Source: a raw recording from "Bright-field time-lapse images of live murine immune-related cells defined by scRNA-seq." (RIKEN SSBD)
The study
The depositors filmed single live mouse cells, then isolated each with an automated cell picker and assigned its type by single-cell RNA sequencing. One set covers three cell lines (T cell, leukemia, hematopoietic progenitor), apparently imaged as a mixture (inferred from the file name); another covers primary blood CD4+ T, CD8+ T and B cells.

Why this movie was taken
It is one of many recordings pairing a cell's bright-field appearance with its sequencing-defined type, and was not chosen for any event. This cell was typed as the hematopoietic progenitor line. Greyscale transmitted light, Nikon Ti2-E, 20x objective, one focal plane; brightness is optical contrast and depends on focus, with no reporter. 30 frames, 1 min apart, 0 to 29 min. The 32 x 32 µm crop was enlarged 4x (0.08 µm per pixel as shown), so fine detail is limited; contrast is fixed. The crop appears re-centred in each frame (inferred), so travel cannot be measured and neighbours may shift. Any other cell in view is of unknown type. No treatment is recorded; medium, temperature and substrate are unknown.

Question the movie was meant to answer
No specific question is stated; what do the cell's shape, outline, internal texture and any contacts look like over 29 min, and do they change?

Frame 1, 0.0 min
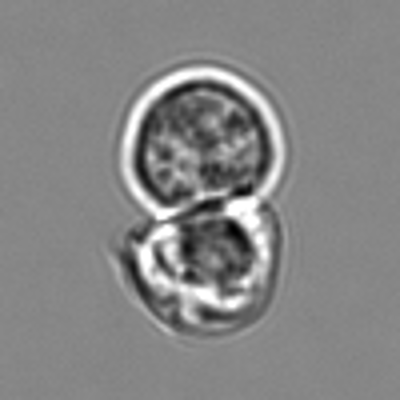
The system is a pair of touching immune-lineage cells, one of which was later typed by sequencing as the hematopoietic progenitor line. The crop is centred near their junction, so I cannot tell which one that is, and the partner's type is unknown. In other work, such progenitors are round cells with a large nucleus and little cytoplasm. Cortical actomyosin under the membrane holds them round, ion pumps keep their volume steady, and adhesion molecules let them stick to neighbours. The recording asks whether shape, texture and contact hold over 29 minutes.

Now the two cells are in very different states. The upper cell, about 12 µm across, looks intact: its smooth, strongly refracting edge fits a taut cortex and dense cytoplasm, and its interior is finely mottled, though nucleus and organelles cannot be separated. It flattens where it meets its partner. The lower cell has a faint, low-refracting outer margin around a compact dark body of 5 to 6 µm, with highly refractile material between them. That could be a dying cell with a shrunken nucleus and swollen, diluted periphery, or a spread, vacuolated cell, perhaps a phagocyte holding an engulfed body. A daughter pair seems less likely given the asymmetry. One frame cannot decide.

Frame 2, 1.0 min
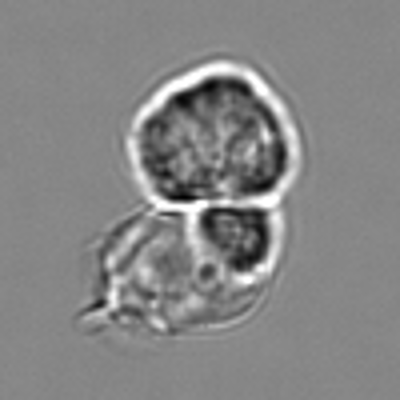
The upper cell is actively reshaping: within one minute its round outline has become angular, with broad corners, flatter sides and a shallow dent. That speed fits uneven actomyosin tension in the cortex, locally pulling in or yielding to internal pressure. It remains strongly refracting and mottled, so nothing suggests that its membrane has failed. Its contact with the lower body is straighter and slightly wider, about 9 to 10 µm, through adhesion, pressing or a tilt of the pair.

The lower body has reorganised even more. Its dark compact part now sits to one side, flattened against the upper cell, so it is deformable. The pale periphery has broadened away from it, carrying a roughly 2 µm vesicle-like ring and a small projection at its far edge. A dying cell with active blebbing, or a spread cell carrying an engulfed or attached body, could both do this, but an inert corpse is less likely. A focus shift may explain some of the lost refractility.

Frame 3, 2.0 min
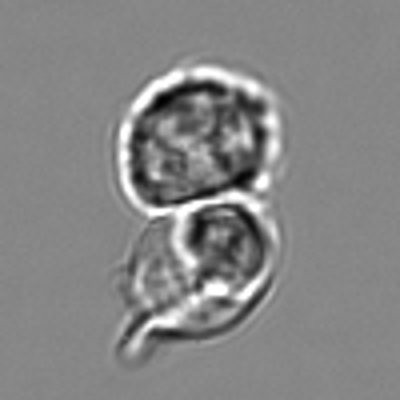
The lower cell is pulling itself together, which looks more like contraction of a living cell than passive swelling. Its pale periphery has narrowed from about 14 to 12 µm, and its far margin has become a strongly refracting band running into a tail about 4 µm long. The small projection seen at 1 min probably became this tail. Actomyosin contraction drawing in the cell body while the tip stays attached could produce it, as could a uropod-like protrusion. This favours a spread, active cell over an inert corpse, though late apoptotic contraction remains possible.

The compact body has rounded up again to about 6 µm, so its flattening was reversible. Whether it is engulfed, attached or the cell's own nucleus is still unclear, and the small ring beside it can no longer be made out.

The upper cell has lost its angular corners, consistent with cortical tension evening out, although its free side near the junction is now slightly knobbly, perhaps from small ruffles or blebs. The cells remain in contact along a tilted, slightly curved interface.

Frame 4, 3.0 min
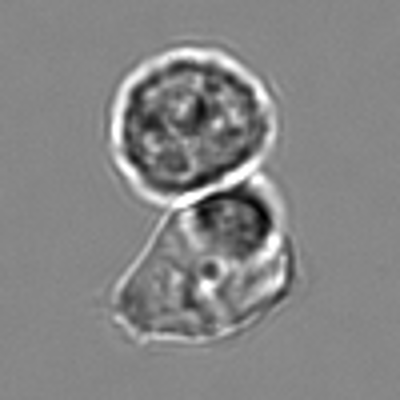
The lower cell has spread again, so the contraction at 2 min was one phase of repeated reshaping rather than the start of a lasting collapse. Its thin periphery has fanned out to about 14 µm, and the 4 µm tail is gone, retracted or absorbed into the advancing margin, which argues against a stable uropod. Actin-driven protrusion probably refills the margin. The nearly straight edge from the cell junction to the far corner suggests membrane and cortex held taut between two anchored points. Such reversible spreading makes a late apoptotic cell less likely.

A ring-shaped inclusion about 1.5 µm across is visible again in the cytoplasm, perhaps a vacuole or macropinosome, though it may not be the one seen at 1 min. The compact body stays near 6 µm beside the junction, either nucleus or cargo.

The upper cell has rounded up and lost its knobbly side, so those bumps were transient. Its contact with the lower cell persists but looks somewhat shorter and more tilted.

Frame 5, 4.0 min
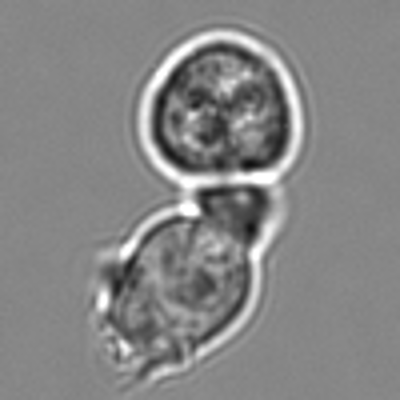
The lower cell appears to have polarised. In one minute it went from a broad fan to an elongated body about 10 µm wide, reaching some 18 µm from the junction compared with about 13 µm before. Its far end carries an irregular, ruffle-like fringe, where actin is probably pushing the membrane out, while its sides have drawn in to a neck 5 to 6 µm wide beside the partner. Its stronger edge refraction fits a thicker, rounder body, though focus may contribute. This coordinated change further weakens the dying-cell reading.

The dark compact body now sits in the neck, squeezed from round to roughly trapezoidal. Because the main body holds its own mottled contents beyond it, the compact body is less likely to be the only nucleus. It may be a rear, uropod-like compartment, or a small cell or fragment caught between the two.

The upper cell has become domed with a flat base about 7 µm across, suggesting that the contact bears load. The attachment holds as the lower cell lengthens, but whether that cell is pulling away cannot be measured here.

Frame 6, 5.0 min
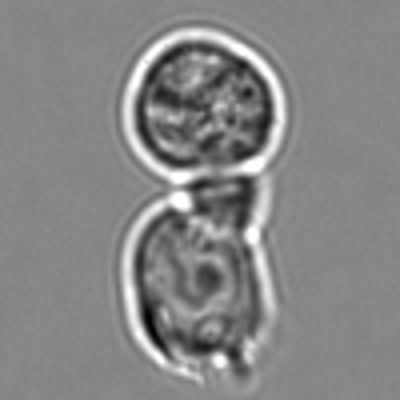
The lower cell keeps its front-to-neck polarity but swings its body by roughly 30° about the neck, so its ruffling end now points almost directly away from the partner. Steering by uneven actin protrusion along the front, with the neck as a hinge, probably explains this, though passive swinging of a loosely attached body is possible. The front has become smaller and the cell has shortened slightly, to about 16 µm from the junction. A ring about 2 µm across lies just behind the ruffles, where a macropinosome could form, but its uptake was not seen.

The compact body is now nearly rectangular and its side runs smoothly into the cell's flank, which favours a neck or uropod-like compartment over a trapped fragment. In the main body, a dark spot within curved, paler bands could be a nucleolus inside the nucleus.

The upper cell has rounded from its dome and its base bulges slightly, so the load on the contact may have eased. Its internal mottling has rearranged, through organelle movement, rotation or focus.

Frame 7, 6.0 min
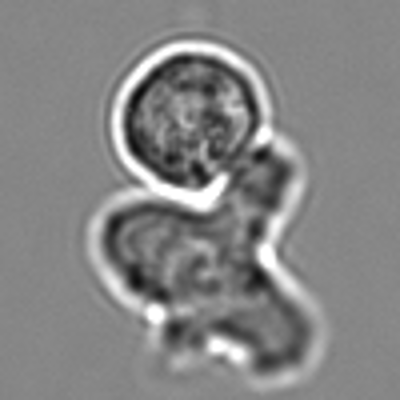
The lower cell has broken its single front-to-neck axis and is pushing out in several directions at once, typical of a motile leukocyte whose actin fronts compete. A smooth, blunt lobe about 5 µm wide extends from its far end, separated by a deep notch from the remaining ruffled margin. Local actin growth could build the lobe, while pressure from contraction at the waist may push cytoplasm into it. The ring behind the old ruffles is no longer visible.

Its main body has also swung back and broadened beneath the upper cell, so the two now nearly cradle it. The neck meets the upper cell's flank rather than its base, across about 4 µm, while a refractile gap separates the two bodies below. The neck may have migrated, or the pair may have rolled.

The compact body now blends into the main cytoplasm without a clear boundary, which fits a part of the lower cell. No bright line separates it from the upper cell either, so contrast in this one frame does not settle which cell it belongs to.

The upper cell stays rounded but slightly pointed beside the attachment, perhaps pulled there; its mottling has rearranged again, consistent with rotation.

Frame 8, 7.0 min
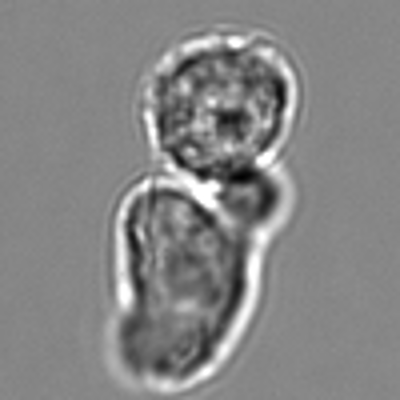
The lower cell has given up its competing fronts and returned to one elongated axis, about 17 µm long. The blunt lobe and notch at its far end are gone, and that flank is now a smooth, strongly refracting curve. On the opposite side of the tip, a faint-edged bulge about 5 µm wide has appeared, probably a thinner new protrusion. One front seems to have lost out to another, through local actin disassembly or cortical contraction, although rolling of the cell could contribute.

The compact body has rounded into a knob of 4 to 5 µm still touching the upper cell. A refractile cleft and paler line now partly separate it from the main body, so it may be a constricted uropod-like compartment or an attached small cell or fragment. The line alone is weak evidence: in another recording of this progenitor line, a knob on a lone cell was marked off by a similar line and later ran into the cell without one.

The upper cell's smooth rim has become thinner and beaded on its free side, suggesting small ruffles or blebs, though a focus change probably sharpens its granular interior.

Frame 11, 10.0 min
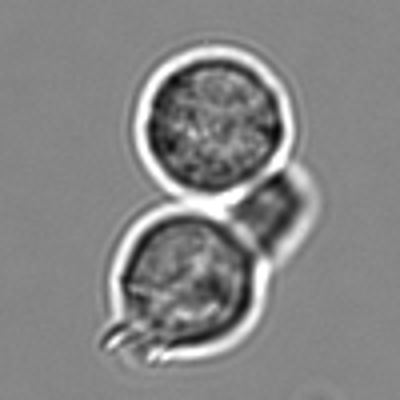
The lower cell has largely lost its elongated axis and rounded up, shortening from about 17 to 13 µm. Contraction came first: by 8 min it was short and broad, with its thin bulge now on the opposite flank. A ragged ruffling fringe then appeared at its far end at 9 min and has narrowed to a tuft of projections about 2 µm long. Cortical actomyosin probably regained control over most of the surface, leaving one patch where actin still pushes, or retraction fibres held by adhesion.

The compact body, 5 to 6 µm across, now wedges between both cells with flattened sides. A refractile line separates it from the lower cell, whose dark edge continues past it, but at 9 min the two merged without a clear boundary. A line that comes and goes within a minute depends partly on focus and tilt, so both a pinched uropod-like compartment and an attached small cell or fragment remain possible.

The upper cell became angular and lobed by 9 min, then rounded smoothly within a minute, consistent with cortical tension evening out, though focus may thicken its rim.

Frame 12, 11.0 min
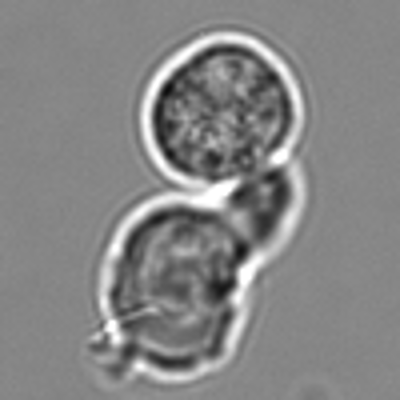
The lower cell has resumed protruding only a minute after rounding up, so that rounding was a pause rather than a lasting arrest. A broad lobe, about 8 µm wide and 4 to 5 µm deep, now extends from its far end, lengthening the cell from about 13 to 15 µm. The lobe is smooth and evenly grey, whereas the mottled contents, probably including the nucleus, stay behind it. Actin-filled cytoplasm that excludes organelles would look like this, as would a pressure-driven bleb. One flank has drawn in at the lobe's base, so cortical contraction may be helping to push cytoplasm forward. The projections beside it have gathered into a knob about 3 µm across, and a fine line running inward from there may be a membrane fold.

The compact body now shares a continuous outer contour with the lower cell, and their dividing line has weakened. Its boundary with the upper cell has faded at least as much, so this could be a pinched compartment of the lower cell or only closer apposition or tilt of all three parts. The upper cell is only slightly more pointed.

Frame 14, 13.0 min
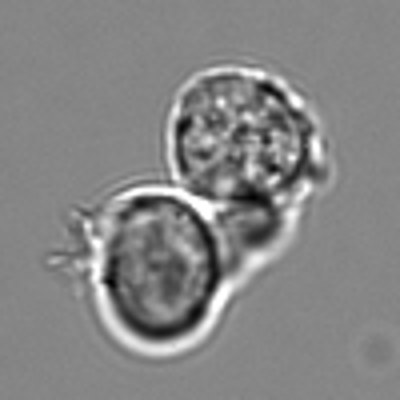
The lower cell has swapped its broad protrusion for a compact body with fine projections. Within a minute of its appearance, the 11 min lobe had been taken into a smooth ellipse about 15 µm long, with ruffles kept at one end. By 13 min the cell had contracted to an oval of about 9 by 12 µm. Cortical actomyosin probably pulled the body in while a patch on its free flank, roughly 65° off the line leading away from the partner, stayed extended as thin, branching threads up to about 4 µm long. These could be actin-filled filopodia or retraction fibres left on adhesions.

The compact body, squeezed at 12 min, is wedged broadly between the cells again. The lower cell's dark edge runs unbroken past it, as a separate small cell or fragment would allow, but such edges have come and gone before, so a pinched compartment remains possible.

The upper cell became angular, then raised a ruffle or bleb 1 to 2 µm deep on its outer flank. Its rim thinned while its partner's thickened, suggesting that the two now sit at different heights.

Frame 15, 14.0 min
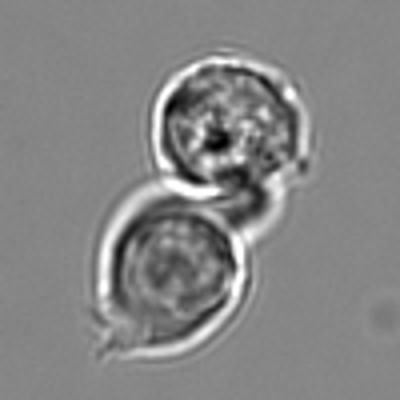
The lower cell is loosening from its contracted oval and repolarising. It has become a broad teardrop, with its tuft of threads at the pointed end. That end has swung roughly 45° from the flank to face more directly away from the partner, and the threads have shortened to about 2 µm. Retraction combined with rolling could explain this, as could a shift of the actin-rich patch.

A round, mottled body about 8 µm across, probably the nucleus, now stands apart from smoother cytoplasm toward the tip and beneath the upper cell. That smooth layer appears to run into the compact body, which has narrowed into a curved, hook-like strap. This again favours a constricted, uropod-like compartment over a separate small cell, although overlap in depth could mimic continuity.

The upper cell has rounded and mostly withdrawn its outer ruffle, leaving a small knob. A refractile band now outlines part of its base, so its clearest attachment is through the strap. The new dark interior spot could be a dense inclusion or a focus effect.

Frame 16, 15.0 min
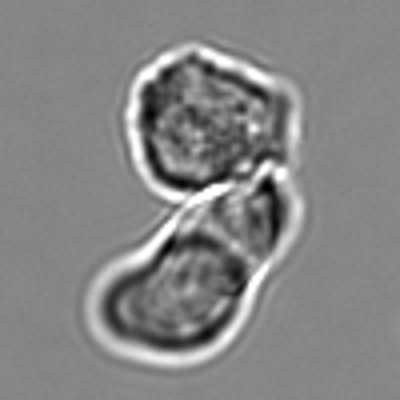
The lower cell has narrowed and bent rather than lengthened: its teardrop body, about 10 µm wide, is now a curved body about 8 µm wide and 13 µm long. Together with the bridge to its partner it spans about 18 to 19 µm, as it did at 14 min. A smooth, blunt lobe 6 to 7 µm wide now occupies roughly the place where the thread tuft was. The threads were retracted or engulfed by the lobe, so they were probably not lasting anchors. With no ruffles at its edge, the lobe fits pressure-driven outflow, with the indented flank behind it suggesting contraction, though smooth actin-driven growth is possible.

The curved strap has opened into a wedge about 6 to 7 µm across, crossed by pale lines that could be membrane folds. Nearly straight flanks run from it into the main body, suggesting a stretched, tethered rear and again favouring a deformable compartment. A pale line still crosses the junction, so a tightly attached separate cell remains possible.

The upper cell has become polygonal again and gained a smooth outer margin 1 to 2 µm wide, probably a small lamella or bleb. Its dark spot is gone, so it was probably focus-dependent or moved out of the focal plane.

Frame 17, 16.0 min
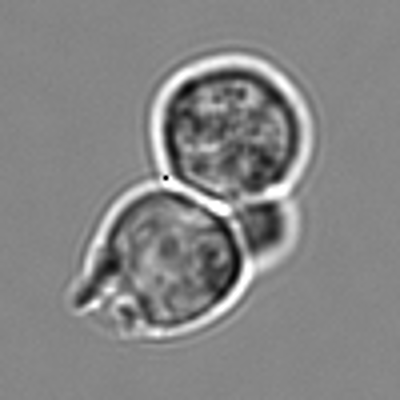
The lower cell has rounded up again, its main body changing from a curved shape about 13 by 8 µm to one about 11 to 12 µm across. Its smooth lobe has gone, and the same end now carries a tapering finger about 4 µm long and a shorter knob. The 11 min lobe also gave way to fine projections within two minutes, so this cell may alternate between pressure- or actin-driven outflow and cortical contraction. The projections could be lobe membrane left behind as folds or retraction fibres, or new actin-driven protrusions.

Rounding has brought its main body against the upper cell along a nearly straight refractile interface about 6 µm long. The wedge has shrunk to a squarish body of 4 to 5 µm, and the lower cell's rim runs unbroken past it. Both of its boundaries, toward the lower cell and toward the upper, are now equally sharp, so this frame does not favour a tethered rear over a small attached cell or fragment.

The upper cell has lost its corners and outer margin, consistent with renewed, even cortical tension.

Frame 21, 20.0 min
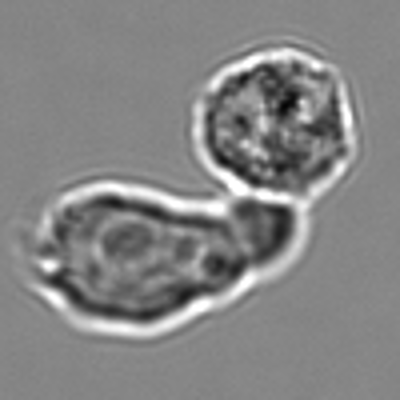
The lower cell goes through another protrusion cycle, then stretches away from its partner, revealing which contact actually holds. At 17 min its finger and knob have become a tuft of branching threads. By 18 min a thin, ribbed sheet with a pointed corner fans out beside the upper cell, as actin-driven spreading could produce. This is gone by 19 min, leaving a rounder body with a ruffled end. Within the next minute the cell elongates to about 22 µm including the compact body, its longest so far, probably through frontal protrusion plus squeezing of its flanks.

Its main body has peeled from the upper cell, so the straight interface at 16 min was loose apposition. Only the compact body still bridges them, across 4 to 5 µm. Its outer contour has run into the lower cell's since 17 min, reviving the tethered-rear reading, though a faint dividing line still allows a separate adherent cell. A round, pale-rimmed structure in the main body could be a nucleolus or vacuole.

The upper cell turns polygonal again after rounding, consistent with uneven cortical tension; focus may coarsen its texture.

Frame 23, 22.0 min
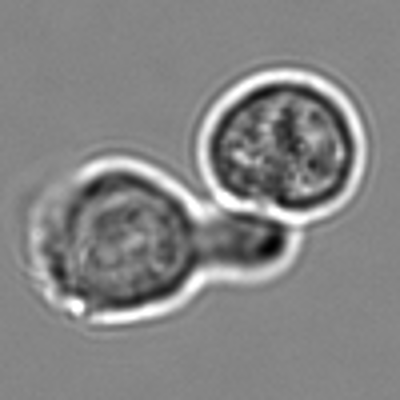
The lower cell has drawn its contents into a round body and left a smooth stalk attached to its partner, the clearest sign yet of leukocyte-like front-rear polarity. At 21 min the compact body stretched from a wedge into a pale-necked link. By 22 min it is a grey stalk about 8 µm long and 4 to 5 µm wide with a dense spot at its tip, and both outer edges flow into the main body. A bright line now separates it from the upper cell but not from the lower. In other leukocytes, contractile, adhesive uropods look like this, and T cells can hold another cell by the uropod for more than 20 min while moving (PMC2965768). A faint dark edge still crosses the neck, so a closely attached separate body is not excluded.

Concentric pale arcs about 7 to 8 µm across probably outline the nucleus in the main body. The front passed through a ragged, thread-bearing stage, then became a thin, ruffled cap swung toward a different flank, probably by redirected actin growth or rolling.

The upper cell formed a corner at 21 min, then rounded smoothly, as even cortical tension would produce. Its contact with the stalk holds.

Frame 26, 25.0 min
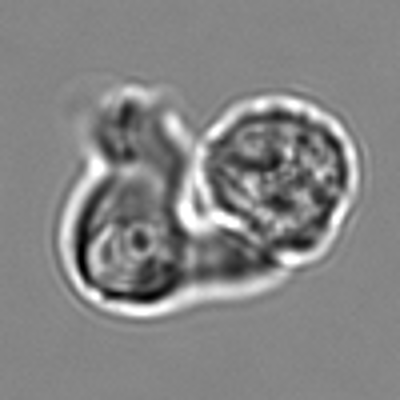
The lower cell turns its front through roughly a right angle while its tail stays anchored. By 23 min its thin cap had spread into a wide, ruffled fringe facing away from the partner, and by 24 min the activity was concentrated in fingers at one corner. Within the next minute a blunt, ruffle-tipped lobe about 7 µm wide extended from that side, next to the upper cell. Competing actin fronts probably resolved in that corner's favour, with contraction at the lobe's base pushing cytoplasm forward.

The stalk has flattened into a tapering wedge along the upper cell's base, and its smooth outer edge supports a uropod-like rear. The round body near it holds a compact dark spot about 1 µm across with a sharp pale ring, present since 23 min. At 23 min it lay apart from a larger, diffuse dark patch in the nuclear area, so it is more likely a granule, lipid droplet or vesicle behind or over the nucleus than the nucleolus.

The upper cell was drawn to a blunt point at the tail's tip at 24 min, suggesting load on the contact. The dark patch there could be gathered organelles or overlap with the tail. Its outline is now polygonal and beaded.

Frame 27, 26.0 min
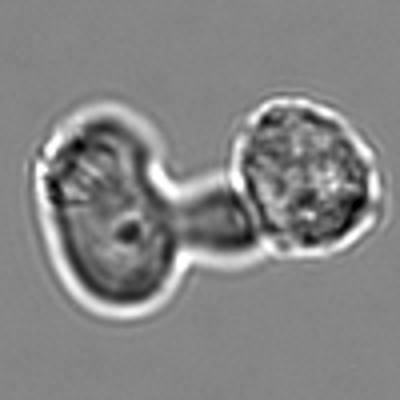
The lower cell has moved its contents into the new lobe and now stands clear of its partner, with only the stalk connecting them. The narrow lobe beside the upper cell has widened and merged with the body into a smooth bean shape about 16 µm long, still stretched in the lobe's direction. Cytoplasm probably flowed in as the cortex at the lobe's base relaxed, rather than the lobe simply being withdrawn. Ruffles have left the lobe's tip and are confined to the flank opposite the stalk, where fine ribs run inward, probably membrane folds or actin bundles, so the corner's lead as the active front was brief.

The stalk has changed from a wedge lying along the upper cell's base to a blunt cylinder, about 6 µm long and 5 µm wide, meeting it end-on. Its flanks run into the body without a clear dividing line, whereas a distinct pale line separates it from the upper cell. This further supports a uropod-like rear adhering at its tip. The compact dark spot persists near the stalk, consistent with an inclusion carried in the rear of the body.

The upper cell is slightly flattened at the contact and remains angular, with a small ring-like bleb or vesicle beside the stalk.

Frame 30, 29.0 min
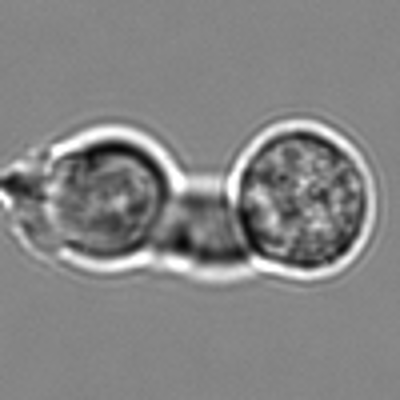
The lower cell ends the movie with clear front-rear polarity, its rear still attached to the partner. At 27 min it spread into a wedge with a blurred, out-of-focus tuft at its far end. It then drew into a tilted oval with a stalk only 3 to 4 µm long, and by 29 min it had rounded to 9 to 10 µm. The stalk is now about 6 µm long and wide, while ragged projections point directly away from the partner. Actin protrusion in front and contraction behind probably drive this.

The compact dark spot was still in the rear of the body at 27 min. A broader dark patch sat at the body's rear corner at 28 min, and another now lies in the base of the stalk. If these are the same inclusion, it has moved rearward into the stalk, which would support a continuous uropod, but their sizes differ and a boundary line crossed the neck at 28 min, so the link is unproven.

The upper cell has rounded smoothly. Over 29 minutes both cells kept reshaping without visible rupture and stayed in contact, which favours living cells.

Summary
Two touching immune-lineage cells stay attached and keep reshaping throughout, so both are probably alive. The initially lower cell behaves like a motile leukocyte. It starts as a thin, spread cell around a compact body (0 min), contracts and respreads (2-3 min), then polarises with a ruffling front and a neck at its partner (4-5 min). Afterward it alternates between smooth lobes (6, 11, 15 min), contracted bodies with fine projections (13, 16 min) and stretched shapes, spanning about 22 µm with the compact body at 20 min; a ruffle-tipped lobe at 25 min is filled by the cell body within a minute. Actin protrusion and actomyosin contraction probably drive these cycles. From 21-22 min the compact body looks increasingly like a uropod-like stalk that holds the partner, while ruffles face away at 29 min.

The partner stays rounded, 11-12 µm across and densely mottled. It turns angular (1, 9, 15, 20 min) and rounds up again within minutes, as a cortex with shifting tension would. Focus changes affect some of the apparent texture.

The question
The movie answers this partly. Shape and outline clearly change in one cell (0, 5, 11, 20 and 29 min) and modestly in the other. The contact persists in every frame, but narrows from a broad junction (0 min) to a link through the compact body (20 min) and then the stalk (29 min). Internal texture rearranges in both cells, although rotation, organelle movement and focus cannot be separated.

The movie does not show which cell was typed as the hematopoietic progenitor, because the crop follows the joint outline of the pair. Other recordings do not settle it: two cells typed as this line carry a stalk or knob about 4-5 µm wide without a partner, but one typed as leukemia shows ruffles and lobes like those of the motile cell. Whether the compact body is continuous with the motile cell also remains unproven: outlines merge at 22 and 26 min, but boundary lines recur.

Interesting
1. The stalk could be an adhesive uropod of the motile cell, a process of the partner, or a small cell or fragment between them. I favour the first with moderate confidence. From 20 min its bright line is stronger toward the partner in nearly every frame, and similar stalks occur on lone cells of this line, where a dividing line at the neck can come and go. Cultured human CD34+ progenitors also form uropods rich in moesin, CD43 and CD44 (PMC2794375). A membrane dye in one cell, with 3D imaging, would test continuity; staining for CD44 and phosphorylated ERM proteins would test uropod identity.

2. The axis of the pair swings by about 90°, mostly after 15 min (about 24° by 16 min, 48° by 20 min and 90° at the end). The distance between the main bodies does not grow steadily: it is about 10 µm at 0 min, 13 µm by 4 min, 10-11 µm at 16-18 min and about 15 µm at 20-22 and 29 min. The motile cell may be towing or pivoting around its partner in bouts. The rotation is clear, but its cause is uncertain, since flow or rolling could contribute. Uncropped tracking with fixed landmarks, and Arp2/3 or myosin inhibition, would test this.

3. Smooth lobes repeatedly disappear within one to two minutes (6-7, 11-13, 15-16 min), the last two leaving threads or fingers. The cell may switch between blebs, which in other cells expand by pressure from the contractile cortex (PMC3989058), and actin-driven protrusions. Confidence is low to moderate, because one-minute sampling misses the transitions. Faster imaging of LifeAct with a membrane marker would show whether lobes begin without actin.

